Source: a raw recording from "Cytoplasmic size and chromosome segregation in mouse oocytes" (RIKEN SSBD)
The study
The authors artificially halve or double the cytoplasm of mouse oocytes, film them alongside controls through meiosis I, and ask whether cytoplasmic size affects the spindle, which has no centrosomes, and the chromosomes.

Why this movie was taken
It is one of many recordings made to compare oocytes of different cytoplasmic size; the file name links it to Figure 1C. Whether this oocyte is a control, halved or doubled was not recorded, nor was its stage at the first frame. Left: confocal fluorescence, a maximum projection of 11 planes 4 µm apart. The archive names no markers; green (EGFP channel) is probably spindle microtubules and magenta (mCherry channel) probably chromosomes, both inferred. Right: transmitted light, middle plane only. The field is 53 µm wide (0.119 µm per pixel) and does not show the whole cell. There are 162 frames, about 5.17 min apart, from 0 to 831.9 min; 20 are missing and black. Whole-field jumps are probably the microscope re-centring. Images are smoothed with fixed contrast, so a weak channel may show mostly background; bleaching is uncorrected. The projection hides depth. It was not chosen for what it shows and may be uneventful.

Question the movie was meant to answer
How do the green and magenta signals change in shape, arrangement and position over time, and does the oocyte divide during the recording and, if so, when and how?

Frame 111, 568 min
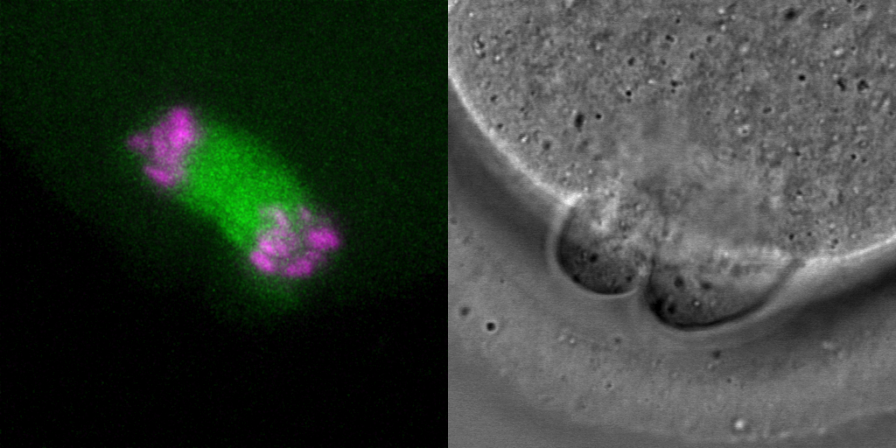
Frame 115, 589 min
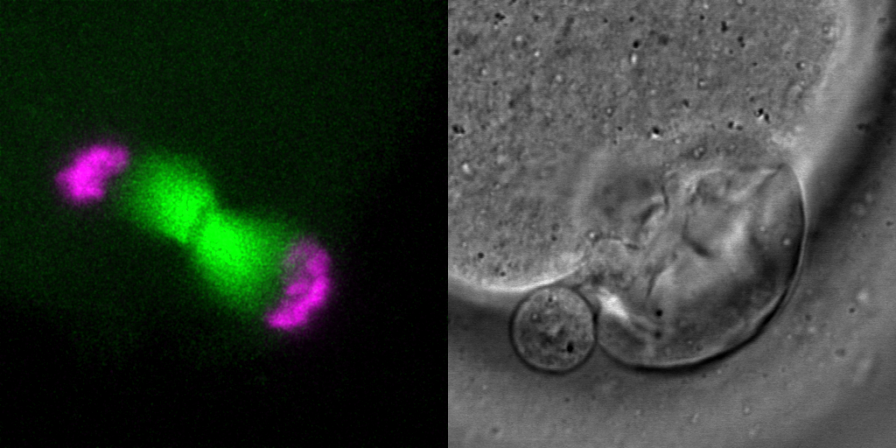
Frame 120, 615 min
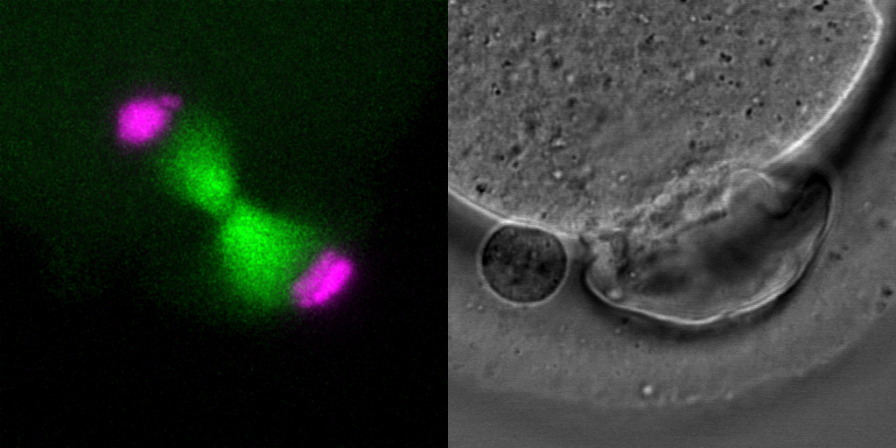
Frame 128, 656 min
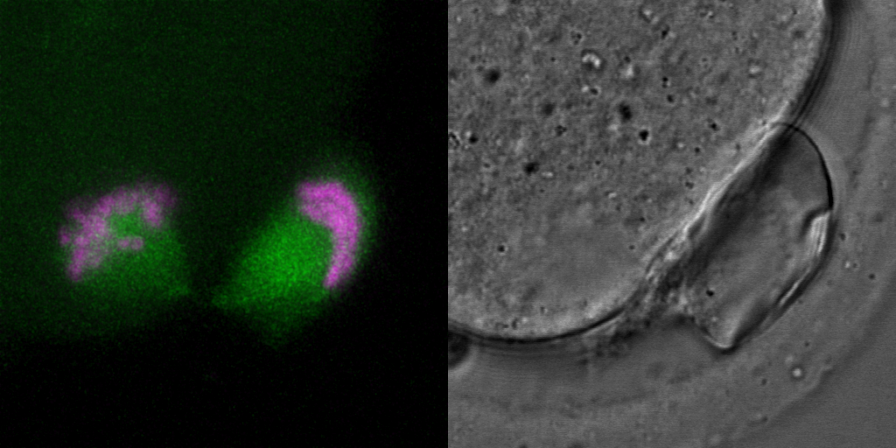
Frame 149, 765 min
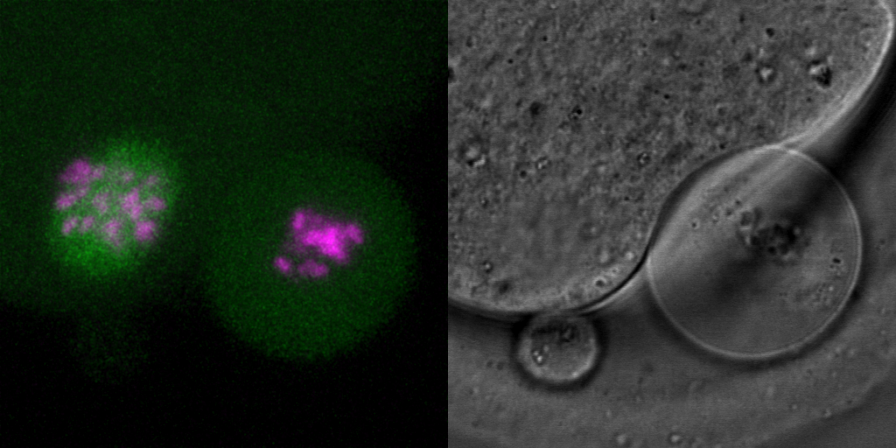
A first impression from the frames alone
The oocyte raises two cortical lobes at anaphase; the chromosome-free one becomes a sphere that outlives the polar body. Frames: at 568 min there are two bulges with a cleft between them, next to a side-on spindle. By 589 min one is the polar body and the other a sphere about 10 µm across without chromosomes. It is still round at 832 min and keeps faint microtubule-channel signal after the polar body lost its own. Known: chromatin can induce cortical protrusion through Ran-GTP, and meiosis II spindles lying parallel to the cortex are described as making two protrusions of which one regresses. Inference: here, in meiosis I, the losing lobe was pinched off instead of being resorbed, so a contractile furrow may have closed around a lobe with no spindle midzone through it. The notes say another oocyte in this dataset does the same, so it may be a recurring outcome of late or incomplete spindle rotation, possibly linked to oocyte size.

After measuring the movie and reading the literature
Dividing egg cells form a chromosome-free ball
In all three recordings of mouse egg cells that divided, two bumps rose at the surface and a small ball without visible chromosomes then sat beside the cell; in two of the three it could be followed from the bump that did not become the polar body.

Not tested, and not testable here: whether the sphere is cut off from the oocyte, whether chromatin raises the lobes, and whether spindle angle or cell size matters. What follows is mainly shape.

In three of three oocytes that divided, two lobes rose at the surface at anaphase I and a small chromosome-free sphere was later seen beside the cell. In two of the three (main, L7) the sphere could be followed from one lobe; in L33 two black frames hide that step. L24 did not divide in the frames viewed, so there is no dividing oocyte without it.

In the main movie the spindle lay along the surface, 78-85 degrees from the cortical normal and about 11 um deep. The cortex was smooth at frame 109; at 111 two lobes flanked a cleft opposite the midzone. One received chromosomes. The other was a sphere of about 9-11 um by frame 114, some 16 min later, and was still there at 832 min. Its green stayed near 12 units while the polar body lysed and lost its own, 41 to 3 between frames 149 and 151. So the sphere is independent of the polar body; independence from the oocyte is likely, not shown.

The best account is the two-protrusion arrangement known from meiosis II, where each chromosome set raises a protrusion and the midzone furrows between them (PMC8448345). Left as new is the stage, meiosis I, and the outcome: there the losing protrusion collapses, here it rounds up and stays. Spindles not perpendicular to the cortex are already described in meiosis I (PMC6168559). Sperm-chromatin cones without a spindle were reported never to abscise (PMC2746308), so proof of separation would matter.

Several findings go against a simple version. L33's spindle was oblique at its lobes (70, then 61 degrees) and a second small body appears near its bridge. In L7 the abandoned lobe was roughly 24 um from the retained chromosomes and a third rounded piece appeared. Quick onset and granule-poor content also suit a pressure bleb in manipulated cells.

Maximum projection could flatten the spindle angle and hide a chromosome only by overlap; it cannot create lobes or sphere, which are in single-plane transmitted light. That single plane can, however, miss a stalk. Black frames hide onset in main and the key step in L33. The source paper could not be read beyond its abstract. A membrane marker in 3D and photobleaching would decide.

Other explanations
1. Pressure bleb at a cortex weakened by micromanipulation or by a contracting furrow (about 0.3). For: onset within one or two frames, granule-poor content, an extra rounded piece in L7 and a second small body in L33, manipulation in the study. Against: lobes flank the midzone in main and L7, and no lobes were seen before anaphase.
2. Lobe still joined to the oocyte by a stalk (about 0.4; compatible with either cause). For: it stays against the oocyte in most frames. Against: closed outline in focused frames. Not testable here.
3. Fragment of the polar body. Main: below 0.05, since the lobe is distinct before the polar body closes and survives its lysis. L7: about 0.1, because its polar body is itself lobed. L33: about 0.2, because frames 90-91 are missing.
4. Debris or focus artefact (below 0.03): smooth cortex one to two frames earlier in all three.
5. Flatness exaggerated by projection. The angle is from a maximum projection, so tilt along the optical axis is lost; a flat spindle is least certain in L33, where the lobes overlap.

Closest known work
Nearest: PMC8448345 (opened, passages), meiosis II mouse oocytes: two protrusions over two DNA clusters, invagination facing the central spindle, then rotation. Same geometry. What is left as new: it is meiosis I, and the losing lobe becomes a lasting sphere instead of collapsing.
PMC6168559 (opened, furrowing section in full): meiosis I, spindles not perpendicular to the cortex, furrowing only at the near cortex, one pole may anchor and protrude (Fig. 8f). In the passages read, no second lobe or chromosome-free sphere; its figures and movies were not seen.
PMC3179692 (opened, Results and Discussion): meiosis II, cap protrusion plus unilateral midzone furrow and rotation; no persistent second lobe in the part read.
PMC2746308 (opened, passages): sperm-chromatin cones without a spindle never abscised and regressed; midzone signals considered necessary. Contrast only if the sphere here is truly separated.
PMC7341875 (opened, keyword passages only): larger fragments cleaved after Nampt depletion; concerns large polar bodies.

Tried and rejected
Shrinkage of the sphere: later fits are from defocused frames, so it is not claimed. Spindle angle after protrusion: unreliable, because lobes alter the cell mask (L7 frame 101 gave 32 degrees between 89 and 87; L33 gave 59, 87, 55 at frames 92-94). Corner background in L33 was about 4 units, so its corners were not shown to be empty and its green contrast is not used. Dependence on spindle angle, and comparison by size class: not possible. The dark body in L33 at frames 135-152 is not assumed to be the same sphere. In L7 after frame 175 no round sphere could be picked out in the frames viewed, whether defocused or gone.

